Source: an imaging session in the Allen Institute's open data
# A first day of brain–computer training: one neuron recovers while many cells for licking change shifts

A mouse drank 72 drops of water in under fifteen minutes, licking at much the same rhythm each time. Its motor cortex marked the licking clearly from the first drop to the last, but many of the cells carrying the signal changed. Some fell silent and others switched on within a trial or two, around a smaller core that responded throughout.

The experiment was aimed at something else. One chosen neuron controlled the water spout, and the mouse was meant to learn to drive it. That neuron fell almost silent early in the task and then climbed steeply. Yet most of the rise, and perhaps all, only restored what it had been doing at rest, and the mouse ended up earning water more slowly. On this first day, whatever learning occurred took place in a circuit whose state was shifting from minute to minute.

## The circuit and the task

The cells lie about 150 micrometres below the surface of primary motor cortex, in upper layer 2/3. The mouse, a five-month-old female, expressed the calcium indicator jGCaMP8s in excitatory neurons, so fluorescence gives a smoothed view of their firing. In a single plane, imaged 58 times a second, 284 cells were active enough to follow. Inhibitory neurons were not labelled.

Each trial began with a tone and the spout out of reach. Whenever the chosen cell, the conditioned neuron, brightened past a threshold, the spout stepped closer, faster for brighter signals. If it arrived within ten seconds, a lick released water. The next trial could begin only after the neuron had gone quiet. Of 74 trials, one timed out, and on the last the mouse left the spout untouched. Rest recordings of about two and a half minutes came before and after the task.

The threshold was lowered within the first eight trials. The task was then made harder around trials 20 and 41, so that full speed finally needed 2.8 times as much signal above threshold.

Across many such sessions, mice raise the conditioned neuron's activity over the first 40 trials, most other cells change little, and reward rate climbs (Daie and colleagues, bioRxiv preprint, 2026). The measurements below come from this one session in one mouse. Activity is given as a percentage above a cell's fluorescence floor during the task, or in standard deviations of the cell's own signal.

## The conditioned neuron fell quiet, then came back

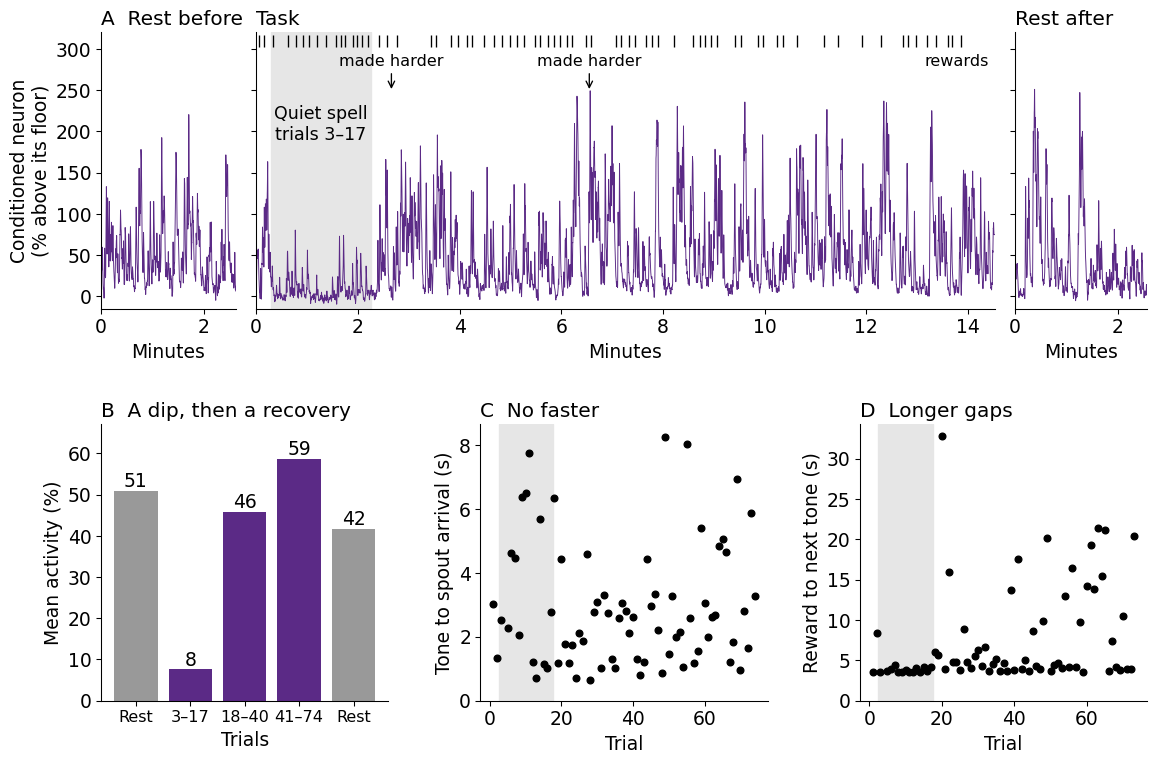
The conditioned neuron was busy before it had any job. At rest it averaged 51% above its floor (44% allowing for a slightly brighter field), and in the first two trials 56%. It then nearly stopped. For two minutes, from trial 3 to trial 17, it averaged 8%. Bursting resumed at trial 18, before the task was made harder, and the average reached 46% in trials 18–40 and 59% in trials 41–74. At rest afterwards it was 42%.

At least two-thirds of the climb from the quiet spell was therefore a return to the resting level. The remainder is uncertain. Late activity was sustained, but its margin over either short rest recording lay within the neuron's ordinary fluctuations.

The rebound was unusually large. Between the quiet spell and the late trials the neuron gained 1.0 standard deviation, third among the 284 cells, while the median cell gained 0.2. That rank depends on starting from this cell's own low point: between the first and second halves of the trials it ranked 23rd. Its 24 nearest neighbours gained no more than distant cells, and the surrounding mesh of axons and dendrites changed in brightness by less than 1%. The neuron was also fairly independent. The rest of the population predicted at most a tenth of its second-to-second fluctuations, a third as much as for a typical clearly recorded cell.

One plausible account is that the start of drinking put the cortex into a state that suppresses this cell, and that the state wore off. Trial 18 was also the first on which the mouse hesitated to collect its water. Licking alone cannot explain the quiet spell, because the neuron was just as quiet between bouts. Reinforcement may also have contributed. Without a period of rewards unrelated to the neuron, the two accounts cannot be separated.

## More activity did not bring more water

The neuron did control the spout. Trials in which it was more active ended sooner (rank correlation −0.77), and its activity between tone and arrival rose from 19% on the average quiet-spell trial to 71% on the average late trial. The harder rule offset that gain. Median travel time was about 2.6 seconds in both periods.

Success itself demanded little. In trials 9–11 the neuron barely left its floor, yet the spout arrived within eight seconds each time, apparently because measurement noise kept crossing the lowered threshold. The near-perfect hit rate is thus no evidence of skill.

From trial 18 onward, the period in which activity could bring the spout closer took up 22% of the time and held 16% of the neuron's activity. The rule itself creates that imbalance, since each trial follows a lull and ends once a burst has done its work. The neuron's resting activity, replayed through the same rule, gave a similar shortfall. Any effect of the tone was modest. Activity in the two seconds after it averaged 53%, against 39% after similarly quiet moments with no tone, and was already climbing when the tone sounded.

Many long bursts came after the reward, with average activity peaking about 4.5 seconds after the drop. Because the next trial waited for quiet, these bursts held up the task. The mean gap from reward to next tone grew from 3.8 seconds in the quiet spell to 9.3 seconds in the late trials, driven by a minority of long waits. Reward rate fell from 7.1 to 4.1 per minute. The published study also saw the gaps lengthen, and its rise in reward rate covers only the first 40 trials. Over that span this mouse held roughly steady, at 5.7 per minute in the first twenty trials and 6.2 in the next twenty.

The neuron behaved as though it had regained its general excitability, with at most a loose tie to the tone. A guess is that its spontaneous bursts earned water so easily that there was little pressure to time them.

## Licking drives two groups of cells in opposite directions

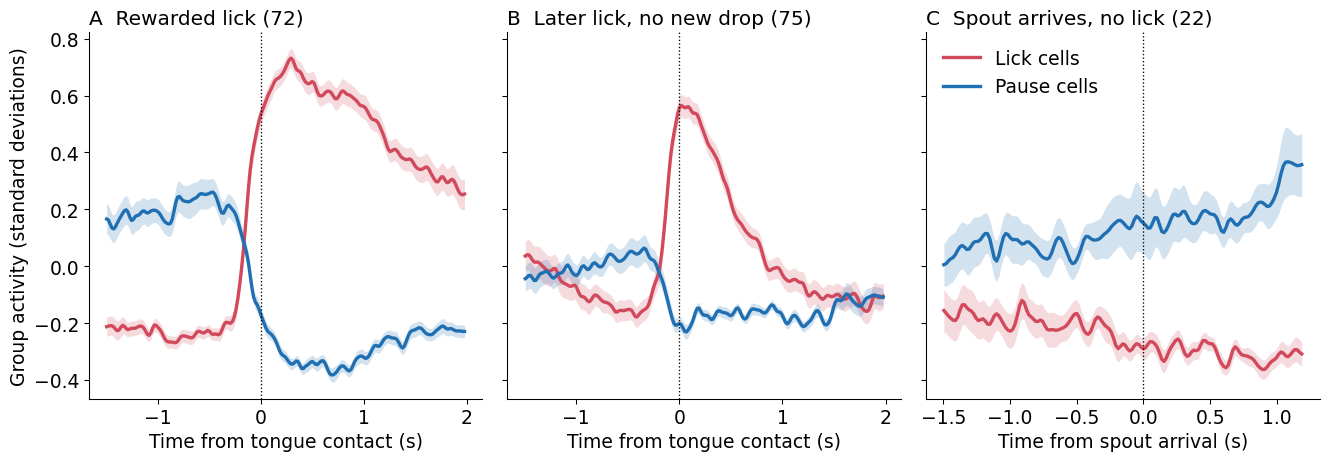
The event that organised this patch of cortex was the lick. At the rewarded lick, 51 cells (18%) became more active and 68 (24%) became less active, where chance would give one or two of each. The conditioned neuron was among those that dipped. I call the first group lick cells and the other 67 suppressed cells pause cells. The median lick cell brightened by 19% and the strongest by 117%. The median pause cell dimmed by 7%. The lick cells began to rise roughly 0.2 seconds before the tongue touched the spout.

These cells followed the action more than the delivery of water. The mouse made 75 later licks that came after a break of at least a second and released no new drop. At those licks, 46 of the 51 lick cells rose and 62 of the 68 suppressed cells fell. Across all cells, the pattern closely matched the rewarded one (correlation 0.86), and the lick cells reached about two-thirds of their rewarded response.

The spout's arrival did little by itself. On 22 trials the mouse waited more than 1.5 seconds before licking. No more than five cells changed at arrival on those trials, and the full switch came when the mouse finally licked. The tone was also a weak driver, raising activity in just eight cells, while many lick cells subsided as the spout withdrew.

Cells within each group fluctuated together, with mean pair correlations of 0.16 among lick cells and 0.10 among pause cells. The two group averages opposed each other during the task (−0.34), but hardly at all between bouts of licking (−0.05). At rest afterwards, when lick cells were largely quiet, the averages rose and fell together (+0.47). Their opposition therefore depends on what the animal is doing. Lick cells were scattered among the others, while pause cells were slightly clustered.

Brain movement is an unlikely cause. Licking shifted the image by less than a tenth of a cell's width on average, and after a lone lick the suppression outlasted the shift by about a second. Both groups were evident with or without correction for background fluorescence, although the correction makes the pause cells' dip earlier and sharper.

Tongue and jaw motor cortex is known to encode licking and to be needed for directing it (Mayrhofer and colleagues, Neuron, 2019). Whether the cells here help drive the tongue or receive a copy of its command is unknown. One possible arrangement is that a lick-related input excites the lick cells and also recruits local interneurons, which silence the pause cells.

## Half the lick cells change strength within minutes

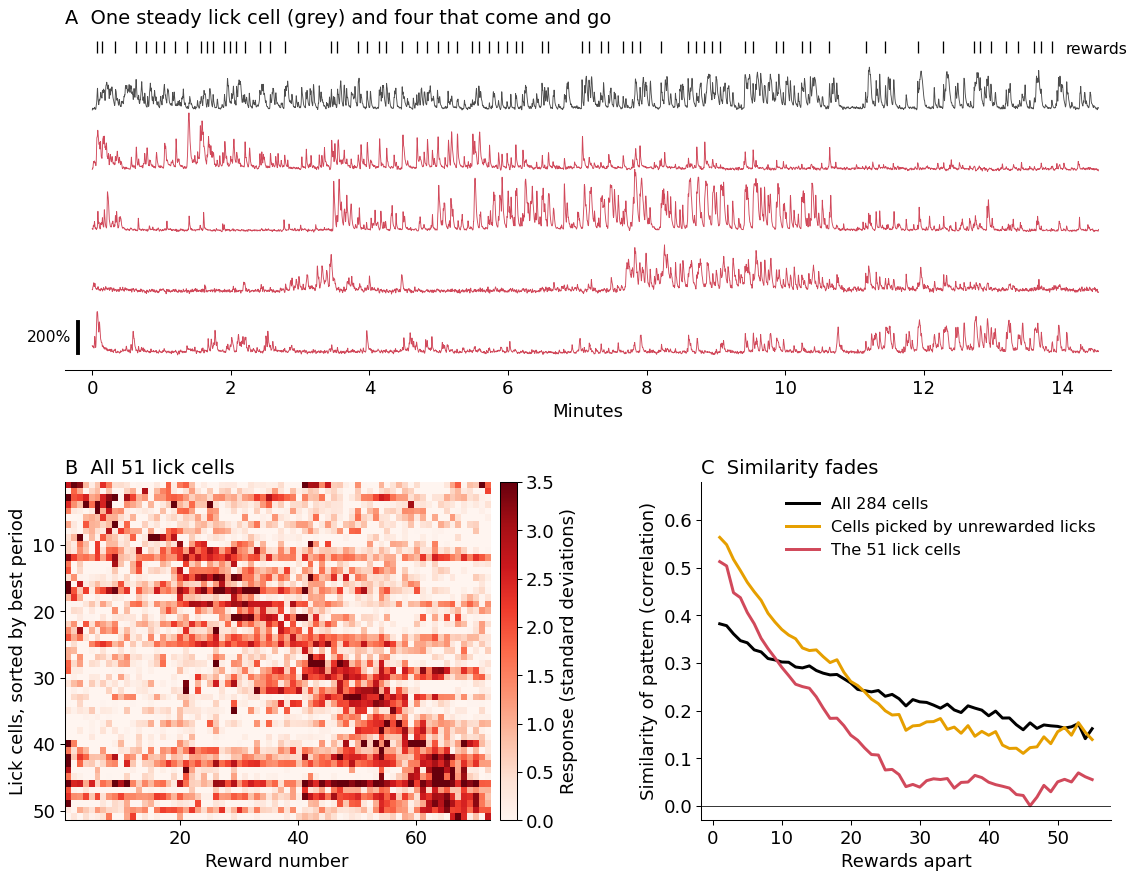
A lick cell's average over the session can hide most of its story. One cell was nearly silent for three minutes, began responding abruptly, responded strongly through the middle of the task and then faded. Another joined near the eighth minute, and another near the eleventh.

Of the 51 lick cells, 28 changed their response significantly between the first and last 24 rewards. Eighteen grew, from a median response of 5% to 52%. Ten shrank, from about 30% to under 5%. Changes occurred through most of the session, but the pattern shifted most sharply at two moments. One was trial 42, just after the task was made harder, when the mouse hesitated longest. The other was near trial 60, as the pause cells began to surge.

The pattern across lick cells thus lost much of its resemblance to itself. Patterns one to three rewards apart correlated at 0.48, and those 30 rewards apart, roughly six minutes, at almost zero. Choosing cells by these same responses exaggerates the loss. Among cells picked by their response to unrewarded licks, similarity fell from 0.54 to 0.17. This was not ordinary trial noise. In those cells, alternate rewards within the first or last third of the session gave average patterns that agreed at 0.84 and 0.93, whereas between those thirds the agreement was only 0.31. Across all 284 cells it was still 0.56.

Cells drifting out of focus could mimic this, but several observations argue against it. The resting brightness of lick cells changed by a median of only 4%, with no clear relation to their change in response. The turnover was just as strong among the 33 cells with the steadiest brightness. Most tellingly, nine of the 18 gaining cells had responded to the very first reward at least as strongly as they did late in the session. They were visible and able to respond from the start.

Changing behaviour is harder to exclude. The lick rhythm quickened slightly, from 7.6 to 8.1 per second, and the tongue's path was not measured. Allowing for licking and trial timing removed about a quarter of the loss of similarity, though anything that trends with time will absorb some of it. In sensory cortex, changes in arousal and behaviour are known to contribute to apparent drift in neural responses (Sadeh and Clopath, eLife, 2022).

My guess is that many cells receive the lick input all along, and that changes of state, acting through excitability or inhibition, decide which of them fire. The early appearance of later recruits fits this better than the growth of new connections does.

## The message survives the turnover

Although individual strengths changed, the division between the groups largely held. Of 45 cells significantly modulated by licking in both the first and last thirds, only three reversed their sign. Thirteen lick cells responded significantly in every third. The lick cells' mean response did not run down either: it was 0.65, 0.93 and 0.90 standard deviations in successive thirds. The pause cells' dip doubled, from 0.3 to 0.65, probably because they had more activity to lose late in the task.

A fixed weighted sum of the population, fitted to the first 24 rewards, told licking from the preceding second with 94% accuracy in the last 24. The reverse direction worked equally well. A downstream neuron that pooled many of these cells could thus detect licking throughout. The best single cell did as well, but the typical lick cell managed only about 63%, where guessing gives 50%. The population probably relies on its steady core and on redundancy, with gains in some cells covering losses in others. This is a coarse message, and finer details of the movement may be less well preserved.

In this circuit, then, cells with no control over the spout switched on for minutes at a time. The conditioned neuron's rise is less distinctive against that background.

## The first rewards come with a burst that never returns

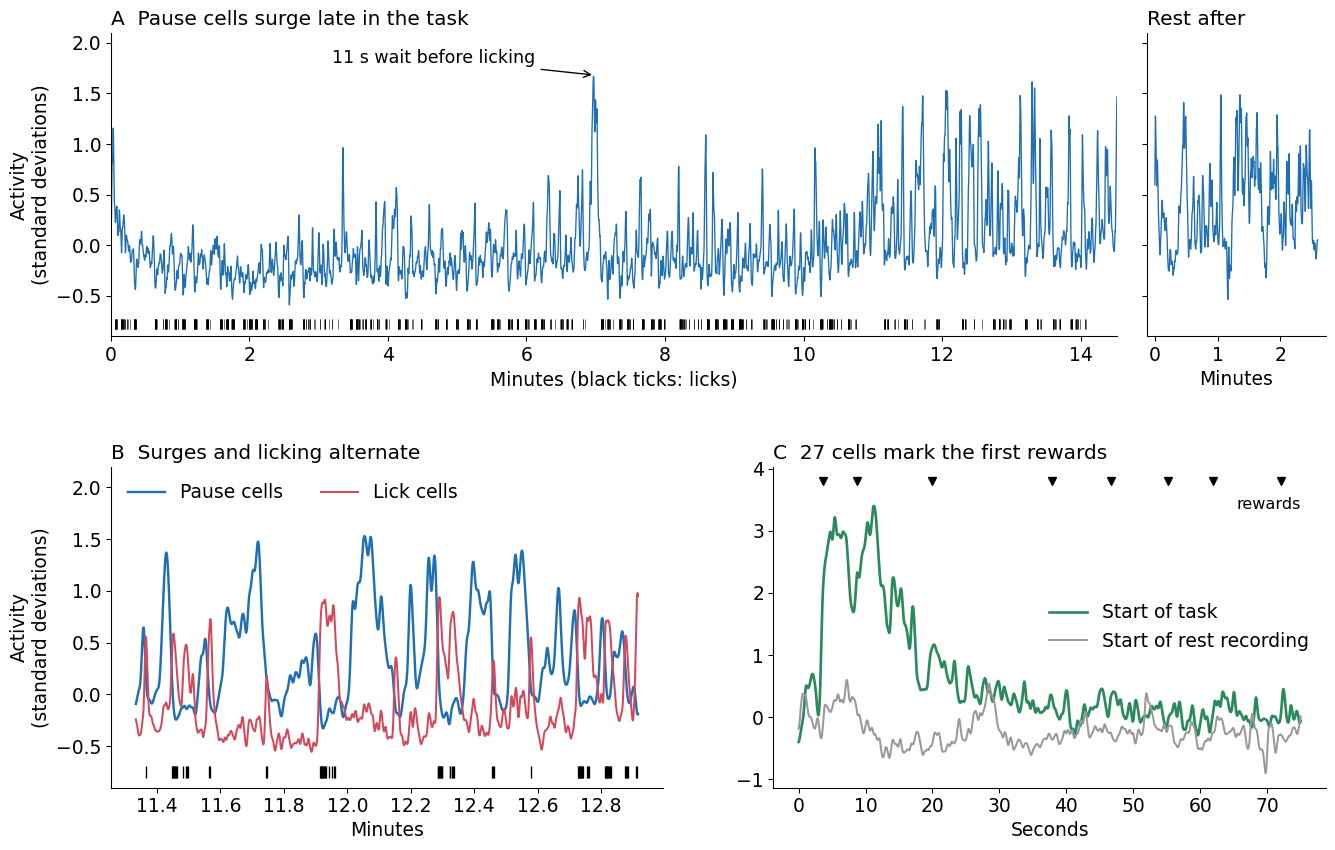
The first reward came with a response that was never repeated (panel C). Over the next 20 seconds, 36 cells averaged more than one standard deviation above their mean. No later 20-second block had more than 20. For 27 of these cells it was the most active block of the session. Ten of the 27 were lick cells.

The group reached 2.8 standard deviations after the first drop, 2.7 after the second and 1.0 after the third. From the fifth drop onward it averaged 0.1. The mouse licked no faster at the start, making 11 and 13 licks in the two seconds after the first two drops, against about 12 later. The burst began just after the spout first arrived, about 0.3 seconds before any water was released. The same cells showed nothing comparable when imaging restarted for the rest recording.

This is a single event, and the cells were identified from it, so its size should be read cautiously. It could reflect arousal at the first chance to drink, carried by a neuromodulator such as acetylcholine or noradrenaline, or an unrecorded movement of the body. The conditioned neuron's quiet spell began as this burst died away.

## In the last four minutes, the pause cells return to a resting pattern

From about trial 61, the pause cells began to surge together in episodes lasting up to six seconds (panels A and B). Surges filled 2.5% of the time before that point, 22% afterwards, and 31% of the later rest recording. The group's activity between licks rose from −0.06 standard deviations in trials 3–39 to 0.41, matching its level at rest (0.39). Longer breaks from licking do not explain this, because equally long breaks early in the task brought almost no surges.

The change was broad. Between licks, 88 of the 284 cells gained more than half a standard deviation and only 14 lost as much. Of 90 cells that licking had suppressed in the first 58 trials, 75 became more active. The surges did not come from background glow, which rose only 3% during them, and the image hardly moved.

Licking fell from 91 to 48 contacts a minute, mostly because rewards were further apart, and it alternated with the surges. Hesitation had appeared earlier and grew no commoner now: the mouse collected each of its first 16 rewards within 0.7 seconds of the spout's arrival, but took more than a second on 23 of the next 56. During the longest wait, 11 seconds on trial 42, the population briefly entered a pattern resembling the late surges (correlation 0.59). However, pause-cell activity just before arrival did not predict how long the mouse would wait, so these cells are not a simple gauge of reluctance.

One reading is that the mouse was slipping in and out of the task as its thirst or interest waned, releasing cells that engagement had held down. The surges could equally accompany fidgeting or another movement that competes with licking. No body or pupil measurements were available to decide.

## What this session adds

In this mouse, upper motor cortex kept a dependable distinction between licking and not licking, while about half the lick cells changed strength over minutes. The circuit also passed through a burst at the first rewards, a long working period and a partial return to rest, all within a quarter of an hour. The conditioned neuron's rise was real, but it was mostly a recovery, to a level not clearly above rest. Comparing only early and late trials would have credited all of it to learning.

